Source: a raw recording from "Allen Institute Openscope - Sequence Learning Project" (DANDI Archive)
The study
Head-fixed mice on a running wheel passively watch three 2 s greyscale natural movie clips (A, B, C) while two-photon microscopy images four visual cortical areas at two depths each. Random-order sessions come before and after training on the fixed order A-B-C. The collection was made to test whether cortical neurons come to predict a learned sequence, and whether several areas share this.

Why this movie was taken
One of many recordings, not chosen for its content. Awake female mouse 687158 (133 days; Cux2-CreERT2;Camk2a-tTA;Ai93 GCaMP6f), three earlier training sessions, 2 min into a random-order session. Posteromedial visual cortex (PM), 274 µm deep. GCaMP6f in upper-layer excitatory neurons brightens when a cell fires. Left: fluorescence, fixed contrast. Right: dF/F against each pixel's median in this clip, 0% black to +75% white; flickering speckle is noise. 142 frames, 0-59.32 s, about 0.42 s apart, each averaging 4 raw frames, so fast events are blurred; smoothed; motion-corrected by the authors; no bleaching correction. Pixel 1.17 µm. Onsets every 2 s from 0.8 s: C A B C B grey grey C A C B A A C C A grey grey C A B B grey grey C A B A B grey; grey also from -1.2 s. Running: 3 s means 6-61 cm/s.

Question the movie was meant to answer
Which cells change in fluorescence, when, and does this relate to clips, grey screen or running?

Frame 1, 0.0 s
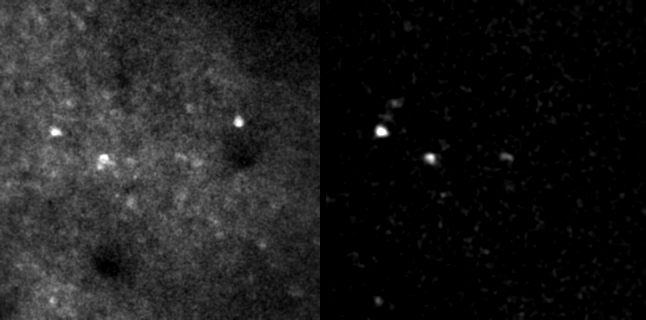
These are excitatory pyramidal neurons in the upper layers of PM, a higher visual area that receives input from primary visual cortex and, in other work, is also modulated by running and arousal. When a neuron fires, calcium enters through voltage-gated channels and binds GCaMP6f, so its soma brightens within a fraction of a second and fades over several hundred milliseconds. Fluorescence is thus a delayed, smoothed report of spiking. Clips in random order, with grey gaps, will test whether particular cells prefer particular clips, or instead follow running or fire spontaneously.

The screen has been grey for 1.2 s, and activity is sparse. One cell is strongly above its own median and a second nearby is clearly active. A third, farther off, is weakly raised, with fainter signals beside the first. Without earlier frames, I can't tell whether this is calcium left from earlier spiking, a response to the change to grey, or spontaneous or running-related firing.

Another soma, beside a dark patch, is bright but has no dF/F signal, so it is near its usual level: probably high resting calcium or indicator expression. The dark patches are probably blood vessels, which lack indicator and shadow tissue below. The diffuse glow is probably mostly out-of-focus neuropil, with most somata near baseline.

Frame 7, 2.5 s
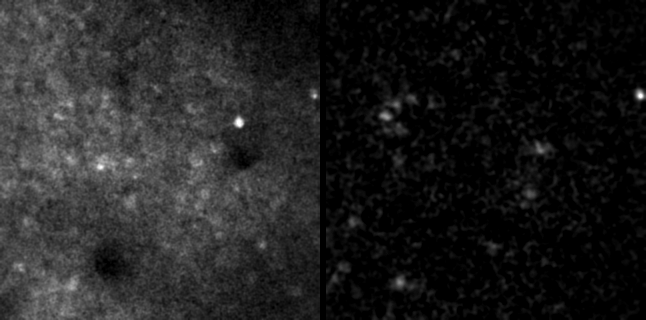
PM answers clip C, which starts at 0.8 s, with a broad weak rise and a switch in the few cells that fire strongly. The two cells active at the start are already losing calcium signal. The weaker one drops sharply to near its median by 0.8 s, while the stronger fades more gradually and is gone by about 2.1 s, so neither was driven by this clip. The slower fade probably reflects a larger calcium load or some continued spiking.

A different neuron, far from that pair, lights up by 1.3 s, within about half a second of clip onset, then decays through 2.1 s: a brief burst that fits an early response to C. The diffuse signal climbs in the same frame and stays up through 2.5 s, with ten or more weakly raised sites, so axons and dendrites of many cells are probably taking part. By 2.5 s another neuron, at the edge of the field, is strongly active, perhaps driven by later content. One presentation cannot separate tuning from spontaneous or running-related firing; C's return at 6.8 s will test both cells.

The soma by the vessel stays bright and steady, as expected for high resting fluorescence.

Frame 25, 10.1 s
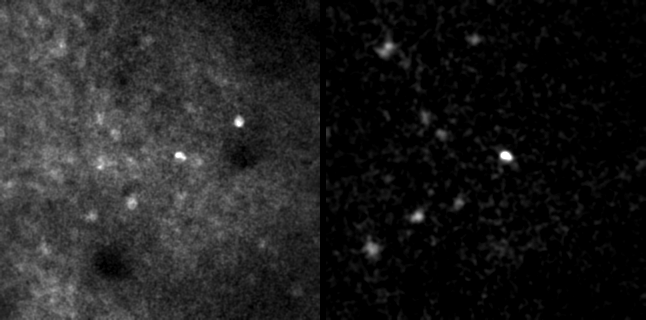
The clearest pattern so far is that a loose group of neurons becomes active late in both presentations of clip C. At 8.8 s, 2.0 s into the second C, several somata in one patch and a separate cell below the lower vessel brighten where weaker signals stood at 2.5 s, 1.7 s into the first. As clip B is only just starting at 8.8 s, too early to drive them, content near the end of C is a plausible cause. Part of the patch is still raised at 3.8 s, during A, so calcium may be lingering or A may also excite it. The mouse runs at a similar 34-40 cm/s around both clips, but arousal is unknown.

Neither strong cell of the first C returns. The early one is dark at 7.2 s, 0.4 s into the second C, when a different neuron near the top fires; the edge neuron from 2.5 s is almost dark by 3.8 s and absent at 8.8 s. A cell lower still beneath the lower vessel peaks at 8.0 s, 1.2 s into C. The intense cell at 10.1 s, 1.3 s into B, was silent 1.5 s into the previous B, so B does not drive it reliably. Activity is weak at 5.0 s, just after B's first onset, and the soma by the vessel stays steady.

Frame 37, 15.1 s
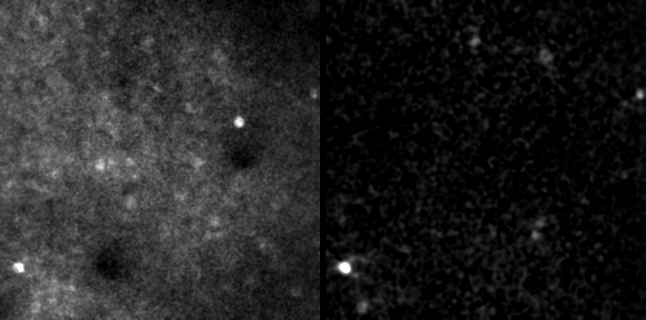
The network quiets when the screen turns grey at 10.8 s, but individual neurons still fire without a clip. Most somata active late in B lose their calcium signal by 10.9 s, and for most of the next 3 s only a few cells stand out, which fits a loss of visual drive. The mouse is back to about 33 cm/s from 12 s while PM stays quiet, so slower running alone does not explain it.

The intense neuron dims at 10.9 s, then is very bright again by 11.4 s, so it fired anew within about 0.6 s of grey onset, before decaying over roughly 2 s. Its firing is therefore not specific to B; grey onset, arousal or spontaneous firing could explain the second burst. A small elongated process brightens at 11.8 s and again at 13.0-13.5 s, probably a dendrite or a cell cut by the imaging plane. Another neuron fires at 13.9 s, 3.1 s into grey, and has nearly faded by 15.1 s, most likely spontaneous or state-related.

At 15.1 s, 0.3 s into C, the neuron near the field edge that fired early in the first C fires strongly again, as the diffuse signal rises clearly. It was silent in the second C, so early-C tuning with failures is plausible. The timing is tight given the frame averaging; C at 18.8 s will test it.

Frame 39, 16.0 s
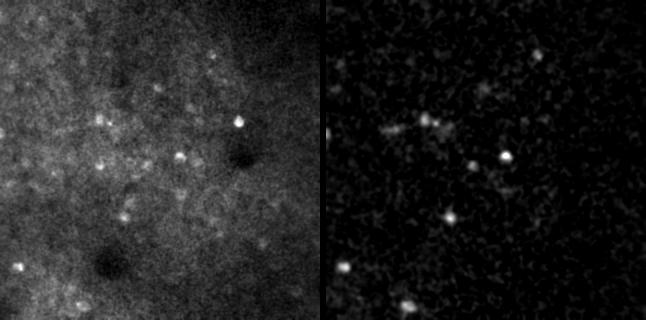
Clip C now engages PM as a staggered relay of single cells on top of a sustained diffuse rise. The early-C neuron near the field edge stays strong at 15.6 s and is weaker by 16.0 s, so its firing has probably slowed while calcium is cleared. By 15.6 s, 0.8 s into C, two others have fired: one stays bright at 16.0 s, probably with further spiking, while the other already dims. The persistent one is the intense neuron that fired in B and again in grey, so it is not specific to any one stimulus.

By 16.0 s more cells join, including one above the lower vessel and one below it, with weaker rises elsewhere. The cell below the vessel also peaked 1.2 s into the second C, exactly this phase, which makes it the first single-cell repeat later in the clip. The small spot and faint streak near the dimming cell may be dendrites or out-of-focus somata.

A few scattered spots of 15.1 s have gone by 15.6 s, but the diffuse signal holds its raised level, so a broad, weak onset response remains possible. The spread of somatic times suits neurons tuned to different moments of the clip, though arousal could also recruit cells. C at 18.8 s will show whether this order repeats.

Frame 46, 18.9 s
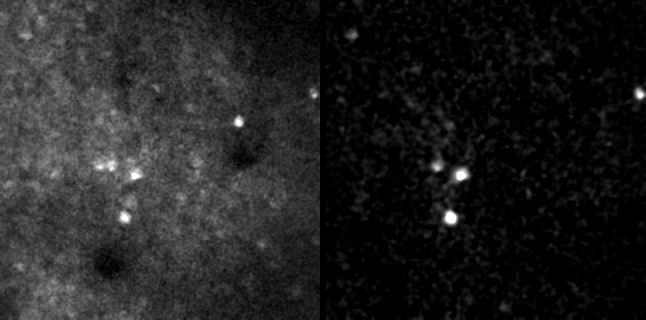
Most neurons still pass activity on in brief bursts, but the cell above the lower vessel keeps firing across a clip change. Its signal peaks late in C (16.4 s), dips at 17.2 s, recovers by 17.7 s and is still strong at 18.9 s. GCaMP6f would fade well within that time, as in the neuron that was bright at 16.0 s, at about half by 16.4 s and nearly dark by 17.2 s, so repeated spiking must be renewing its calcium. That argues against tuning to one moment of one clip; a lasting arousal-related drive is possible.

A small row of signals peaks with another neuron at 16.4 s, then largely fades by 18.1 s, consistent with late-C drive. The diffuse signal is highest at 17.2 s, 0.4 s into A, when more than twenty sites are weakly raised, so the field is more widely engaged than the bright somata suggest. Near the corner, one neuron fires at 18.1 s and a neighbour at 18.5 s, both during A and both brief.

At 18.9 s a pair of neighbours and an edge neuron light up. The edge cell was already weakly raised at 18.5 s, so late A may have started it. C is only 0.1 s old, though the frame averages about 0.4 s, so a very fast C response in the pair is not excluded. The repeat of C's order is still untested.

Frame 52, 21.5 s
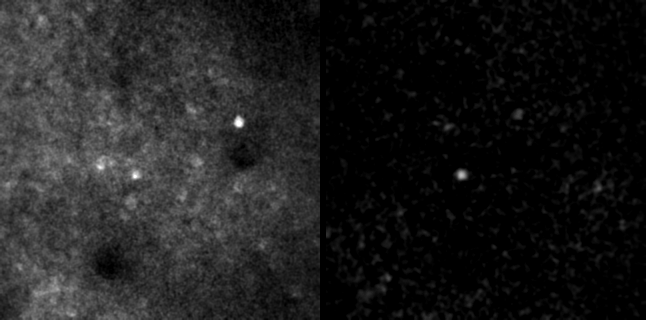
The fourth presentation of C does not bring back the late-C population response, which weakens that earlier pattern, but one cell does keep its time. At 20.6-21.0 s, around the end of C, activity is falling toward quiet, whereas several somata were bright at this phase of the second C. Adaptation, changing arousal or a chance earlier match could explain the difference. The early-C neuron near the field edge is also silent this time.

The cell above the lower vessel declines steadily from 18.9 s and is nearly dark by 21.0 s. It peaked late in the previous C, so C alone does not drive it; its firing has probably slowed while calcium is cleared. Its upper neighbour stays strong until about 20.6 s, so it probably kept spiking, then fades to a weaker signal that persists at 21.5 s.

Cells below the lower vessel fire at 19.8-20.2 s, 1.0-1.4 s into C. The stronger one is the neuron that peaked 1.2 s into both the second and third C, so it has now fired at nearly the same moment in three of four presentations, a good case for tuning to mid-C content. B, 0.7 s old at 21.5 s, recruits few cells, as at its first onset.

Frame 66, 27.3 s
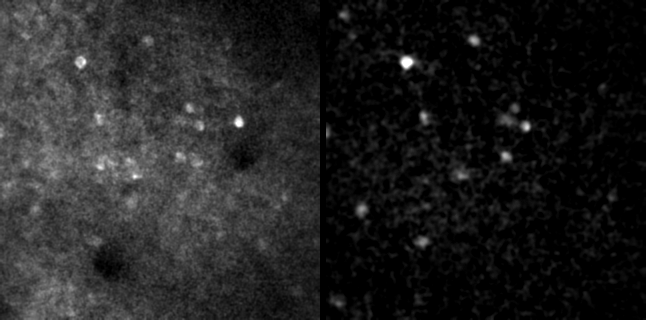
PM swings from near-silence to its broadest activation of this interval as clip C replaces a repeated A. At 24.4-25.2 s, late in the first A and 0.4 s into its repeat, only a few neurons are weakly active. By 27.3 s, 0.5 s into C, more than ten scattered somata have fired and the diffuse signal around them is raised. The strongest was dark at 26.9 s, so it fired within about 0.4 s; its ring shape reflects GCaMP6f excluded from the nucleus. The mouse slows to about 9 cm/s from 27 s, so faster running cannot be the cause; C's early content, release from adaptation to A, or arousal could each explain it. The C repeat at 28.8 s will help separate the first two.

The two A clips also share cells. One neuron in the cluster left of the steady soma is weakly raised 1.6 s into the first and intense 1.3-1.7 s into the second, then mostly fades by 27.3 s. Another, farther left and slightly above, fires weakly 0.8 s into the first and strongly 0.9 s into the second. Both suggest timed A tuning with variable gain, although the second cell also fired late in C at 16.4 s.

The neuron whose signal lingered into B fades by 22.7 s and returns weakly in C. It had lit up just as the previous C began, so its return favours C rather than B.

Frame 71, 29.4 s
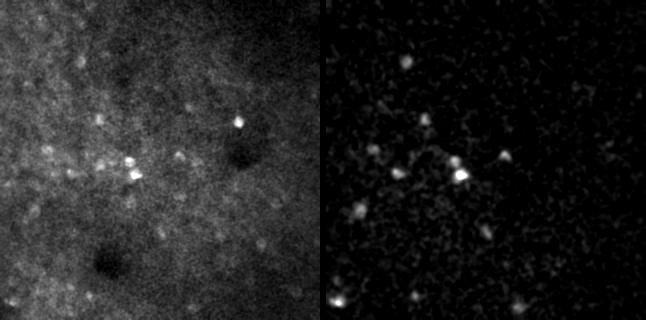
PM responds again soon after the immediate repeat of C at 28.8 s, so the switch from A to C is not needed to recruit cells early in C. By 28.6 s, late in the first C, most somata are dim, again with no late-C group response. By 29.4 s, 0.6 s into the repeat, about a dozen are raised, along with the diffuse signal around them.

The set of cells only partly repeats. A neuron near the left edge, raised at 27.3 s and dark by 28.6 s, is raised again at 29.0 s. A central neuron peaks 1.0 s into the first C, fades, then fires more strongly 0.6 s into the second, joined by a neighbour. It is the cell that lit up as C began at 18.9 s, which strengthens it as an early-C candidate with variable timing. The cell below the lower vessel is raised again at 27.8 s, 1.0 s into the first C, its fourth appearance at this phase.

The ring-shaped neuron stays bright until 28.6 s, probably through continued spiking, but then fades through the second onset, so early C does not drive it reliably. The mouse averages only about 9 cm/s, so both rises occur without fast running; adaptation and arousal could still shape them.

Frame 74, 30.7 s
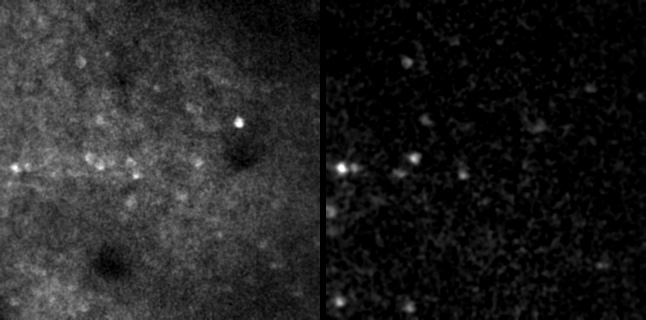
Clip C keeps PM broadly active as one set of neurons hands over to another. The central pair, strongest in its lower cell at 29.4 s, fades by 30.7 s, and several scattered somata drop sharply by 29.9 s, so their bursts were probably brief. At 29.9 s, 1.1 s into C, a neuron left of the pair fires strongly, its already active neighbour brightens, and the cell below the lower vessel joins them. The first of these was also raised at 27.8-28.2 s, 1.0-1.4 s into the previous C, and the cell below the vessel has now fired about a second or more into five of six C clips. Both therefore look tuned to mid-C content. All three then decline as calcium is cleared.

A neuron near the left edge starts rising at 30.3 s and is intense at 30.7 s, with a weaker neighbour. Its rise precedes A at 30.8 s, so A cannot have started it.

The sequence fits cells tuned to successive moments of C. About a dozen sites remain raised at 30.7 s and the diffuse signal is higher than at 29.4 s, so the response has not shrunk, although the patch that lit up late in the second C does not return. The mouse runs at only 6-9 cm/s, making locomotor drive an unlikely source.

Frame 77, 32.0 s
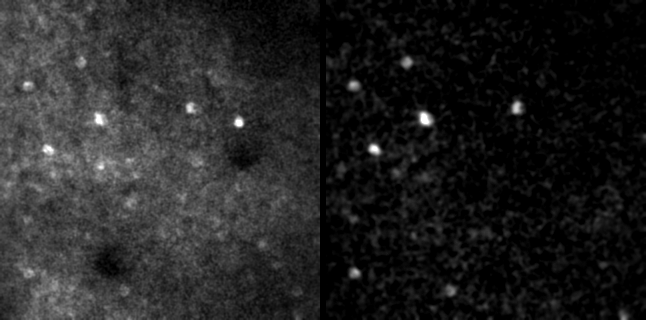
Clip A, which starts at 30.8 s, is followed by a handover between strong PM neurons while the diffuse signal keeps climbing. The neuron near the left edge, firing before A began, fades to almost nothing by 32.0 s as its calcium is cleared. By 31.1 s, about 0.3 s into A, a central-left neuron is bright and another below it flashes. The lower one is dark by 31.6 s, so its burst was brief, while the upper one is brightest at 32.0 s, so it probably keeps spiking. The upper one was active through much of both preceding C clips too, so it is not specific to A.

By 32.0 s, 1.2 s into A, a neuron to its lower left fires abruptly from near baseline. The soma left of the steady cell that fired late in the last two A clips is also clearly raised, having been near baseline at 31.6 s. That is its third A in a row at 1.2-1.7 s, which strengthens late-A tuning.

More than twenty sites are weakly raised at 32.0 s, so the neuropil is widely engaged even though few somata are intense. The mouse averages only 6 cm/s over 30-33 s, so this cannot reflect faster running; arousal is not measured.

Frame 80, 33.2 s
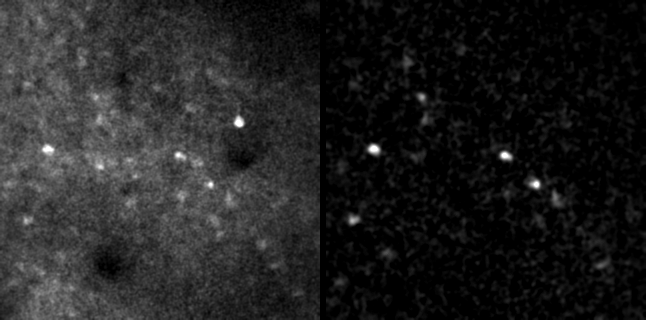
PM reaches its broadest activation so far at the very end of clip A, then quiets quickly once the screen turns grey at 32.8 s. The diffuse signal peaks at 32.4-32.8 s with about sixteen clearly raised sites, and by 33.2 s, 0.4 s into grey, it has fallen sharply. Running averages 6 cm/s before the transition and 28 cm/s after it, so the neuropil moves opposite to speed here, which favours visual or internal drive over locomotion.

The central-left neuron fades steadily through late A. The neuron to its lower left dims at 32.4 s, then is brighter than before at 32.8 s and still strong at 33.2 s, so it fired a second burst, probably too early for grey to have caused it. The ring-shaped neuron of the earlier C also fires again late in A, peaking at 32.8 s and gone by 33.2 s.

Two neurons near the middle of the field are weakly raised at 32.8 s and intense by 33.2 s. The upper is the cell that rebounded at 11.4 s, also about half a second into grey, but it fired in C as well, so grey onset is one trigger at most; the onset at 44.8 s gives a test. The soma left of the steady cell fades from 32.4 s, 1.6 s into A, still within its late-A window.

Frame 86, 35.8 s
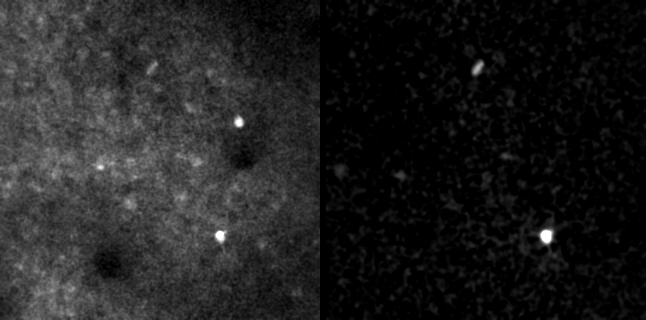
PM settles into sparse firing during grey, and the few cells still active are no longer plausibly driven by clip A. The neuron that fired across the grey transition stays strong until 33.7 s, then nearly vanishes by 34.1 s, so its spiking has probably stopped. The middle pair fades at different rates, the lower cell by 34.1 s and the upper over another half second or so, perhaps from a larger calcium load or a few extra spikes. A cell to the left of the lower vessel peaks briefly at 33.7 s.

Another neuron, right of that vessel, then rises from 34.9 s and is intense at 35.8 s, 3 s into grey. This stepwise climb suggests calcium building up over successive spikes. With the screen unchanged, spontaneous, arousal- or running-related firing is likelier than a visual response, much like the neuron at 13.9 s. The narrow, elongated process that brightened in the previous grey period strengthens again over the same time; it has been dark in the clips between, so it may prefer the blank screen. Its shape suggests a dendrite, probably of a cell outside the imaging plane.

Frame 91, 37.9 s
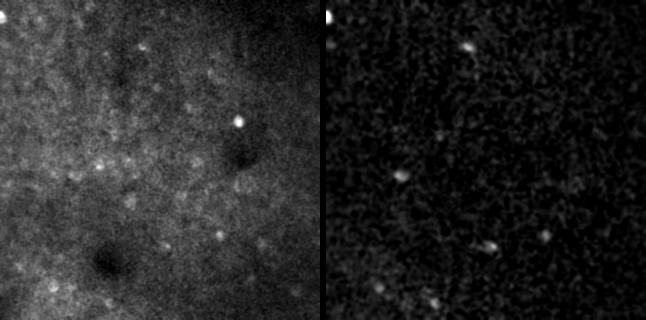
PM's neuropil becomes broadly active around the start of clip C at 36.8 s, while its somata join late. The diffuse signal is already rising in grey by 36.2-36.6 s, then climbs to 37.9 s, where it matches the peak at the end of the previous A. Because the rise begins before C, arousal or running, which picks up from about 28 to 41 cm/s, probably contributes, with the clip adding to it.

The neuron right of the lower vessel stays intense through 36.6 s, so it probably kept spiking in grey. It then shrinks and dims from 37.0 s and is faint by 37.9 s as calcium is cleared. Its decline starts around C onset, which could mean suppression by the clip, or simply the end of a spontaneous burst. The dendrite-like signal fades by 37.4 s.

At 37.4 s, 0.6 s into C, only a few weak somatic rises have appeared, whereas about a dozen cells were raised at this phase of the previous two presentations. By 37.9 s the neuron in the upper-left corner has become intense, and about ten sites are raised, including one near the upper edge and one left of centre. So early-C recruitment of somata varies in timing and membership even when the neuropil response is large.

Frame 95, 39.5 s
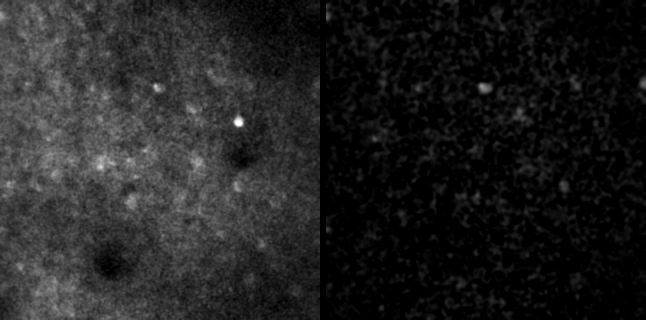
PM replaces its early-C cells with other single neurons as clip C ends and A begins at 38.8 s, and the diffuse signal falls from its peak. The corner neuron fades over about 0.8 s, and the cell near the upper edge loses most of its signal by 38.3 s, so their bursts were brief. At 38.7 s, 1.9 s into C, a neuron at the left edge becomes intense and one left of the steady soma brightens, too early to attribute to A. The left-edge cell is not the neighbour that fired late in the previous C, but it did fire 1.8 s into the fourth C, so it has its own tentative late-C match. There is again no broad late-C group of somata.

By 39.1 s, about 0.3 s into A, a neuron just below the upper vessel flashes, its crescent shape again reflecting nuclear exclusion of GCaMP6f, and it is faint by 39.5 s. Another neuron then rises 0.7 s into A. It is the cell farther left and slightly above the steady soma that fired 0.8-0.9 s into the two A clips near 24 s, so this third match at the same phase supports A tuning, although it was silent in the A at 30.8 s. A at 50.8 s can test it further.

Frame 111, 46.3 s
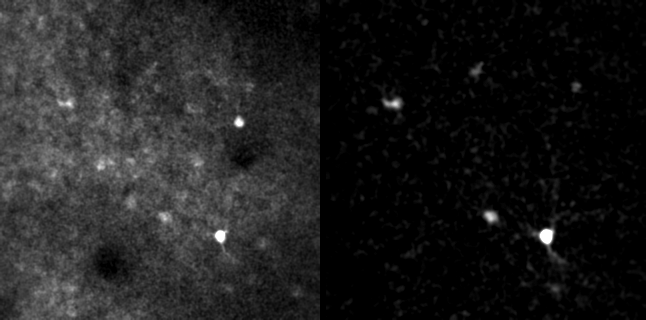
PM responds to two successive B clips with a few strong, cell-specific bursts, and one neuron carries its strongest firing into grey. A neuron well right of the lower vessel is intense from 41.2 s, and its branching dendrites are visible by 41.7 s, 0.9 s into the first B, probably because spikes back-propagated into them. It stays high until 42.5 s, dims through the start of the repeat and is faint 1.4 s into it, so B does not drive it reliably; adaptation is possible. By contrast, a neuron above the steady soma fires 0.4 s into the first B and more strongly 0.5 s into the second, although the earlier B clips did not drive it.

The neuron right of the lower vessel is active at 40.8 s, quiet at 41.7 and 42.9 s, and bright at 44.2-44.6 s. It dips at 45.4 s, then rises again from 45.9 s and is at its brightest at 46.3 s, 1.5 s into grey, with its own dendrites visible. The last surge must be new spiking, not lingering B calcium, so internal state or spontaneous firing is likelier.

The test of grey onset fails for the earlier middle pair: two central neurons are bright at 45.0 s, but they are different cells and the pair stays quiet. Some firing follows each grey onset, but not from a fixed set of cells.

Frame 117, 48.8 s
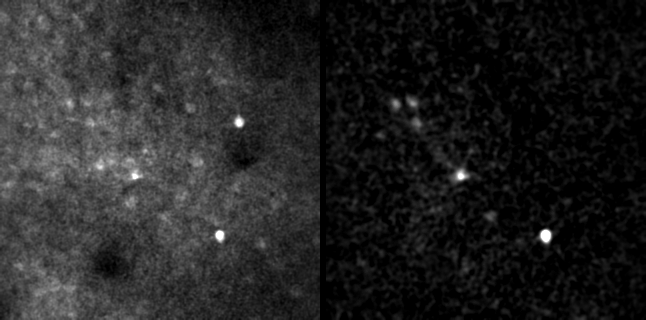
PM stays sparse through most of grey, and the neuron right of the lower vessel holds its calcium high for more than 2 s with no clip. Its dendrites fade by 47.5 s while its soma stays at the display ceiling. Thin processes generally clear calcium faster than a soma, so spiking has probably slowed, though the ceiling hides any decline and some firing may continue. It is the neuron that fired late in grey at 35.8 s, but it also fired in B, so a shared internal state is as likely as a preference for grey. The elongated process seen in both earlier grey periods is lit again, from 46.3 to 48.0 s, a more consistent grey-linked signal.

Other cells fire without a screen change. One near the lower vessel appears at 46.7 s and mostly decays by 48.0 s. The cell between these two nearly fades by 48.0 s, then rises at 48.4 s, so it probably fired again, spontaneously or with arousal or running.

At 48.8 s, as C begins, the central neuron that fired early in three previous C clips lights up, two weaker cells join near the upper-left one, and the surrounding neuropil rises clearly. Its repeated link to C makes a fast response plausible, but this frame is too close to onset to credit C firmly.

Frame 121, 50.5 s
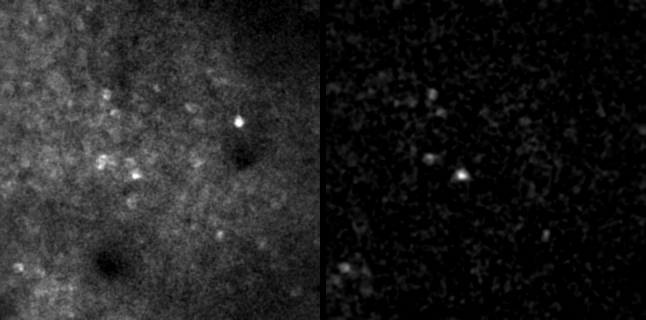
PM responds early in clip C with one of its broadest rises so far, while the neuron active through grey falls silent. At 49.2 s, 0.4 s into C, the diffuse signal equals its highest earlier values and more than a dozen sites are raised. A neuron in the upper-left group becomes intense from near baseline and one of its already raised neighbours brightens. The strongest stays bright at 49.6 s and is faint by 50.1 s, so its burst was brief. The neuron near the field edge that fired early in the first and third C is weakly raised too. This fits an early-C response of many cells with variable gain, though arousal could also recruit them.

The neuron right of the lower vessel dims steadily from 49.2 s and is nearly gone by 50.5 s as its calcium is cleared. The same cell faded after C onset near 37 s, so this repeat makes suppression by C, or loss of a grey-related drive, more plausible, but its burst may simply have ended.

The central neuron weakens by 49.6 s, then brightens at 50.1 s, so it fired again about 1.3 s into C. The cell below the lower vessel, active mid-way through most earlier C clips, stays silent. Late C again recruits few cells.

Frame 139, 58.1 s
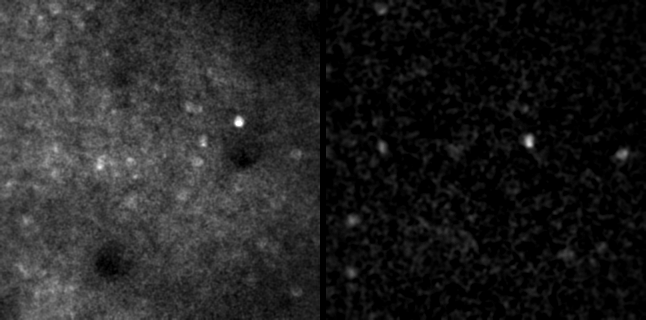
PM gives its clearest clip-linked match so far: a sequence of the same neurons fires in both presentations of A. Two are bright together, one left of the steady soma and one farther left and slightly above, at 51.7 s, 0.9 s into A, and again at 55.5 s, 0.7 s into the next A, with both near baseline in B at 53.0 s. The farther one fired 0.7-0.9 s into three earlier A clips as well. Two others follow at 52.2 and 56.0-56.4 s: the late-A candidate, a separate cell just above the first, and a left-side neuron that also fired late in the A at 24.8 s. The diffuse signal is raised around both early responses, suggesting wider neuropil activity.

An intense left-edge neuron at 51.7-52.2 s also returns at 56.0 s, more weakly, so what varies is largely the gain of the response. Running is fast in both clips, about 60 cm/s, but two of these cells fired at the same phase of earlier A clips at 34 cm/s, so speed cannot be the whole cause.

B has its own tentative repeat: a neuron left of the lower vessel is raised at 54.3 and 58.1 s, 1.5 and 1.3 s into B, as it was 1.5 s into the first B, while most of its co-active cells differ. It also fired in grey at 33.2 s, so it is not exclusive to B.

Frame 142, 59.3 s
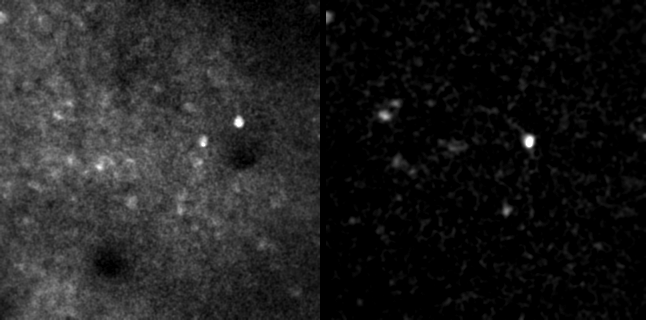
PM hands activity from late clip B to a different few neurons as the screen turns grey at 58.8 s. The neuron left of the lower vessel goes from weak to intense by 58.5 s, 1.7 s into B, then is nearly dark by 59.3 s, so its burst was brief. Several upper-left somata rise together by 58.9 s, with a slight lift in diffuse signal. That is too soon for grey to be the cause, so late B or internal state is likelier. Two stay raised at 59.3 s, one brighter, probably through further spiking.

A neuron below and left of the steady soma, raised at 58.1 s in B, fades, then fires intensely 0.5 s into grey, with faint processes that may be its dendrites. It lies about 25 µm from the nearest A-responding cell, which stays near baseline, so the A matches are not contradicted here.

Overall, PM shows sparse firing whose membership follows the clip more than it first appears: several neurons fire at a fixed moment of A or C in most presentations, but with failures and changing gain. Three-second running means do not track the general level of activity, so locomotion is not its main driver, although arousal is unmeasured.

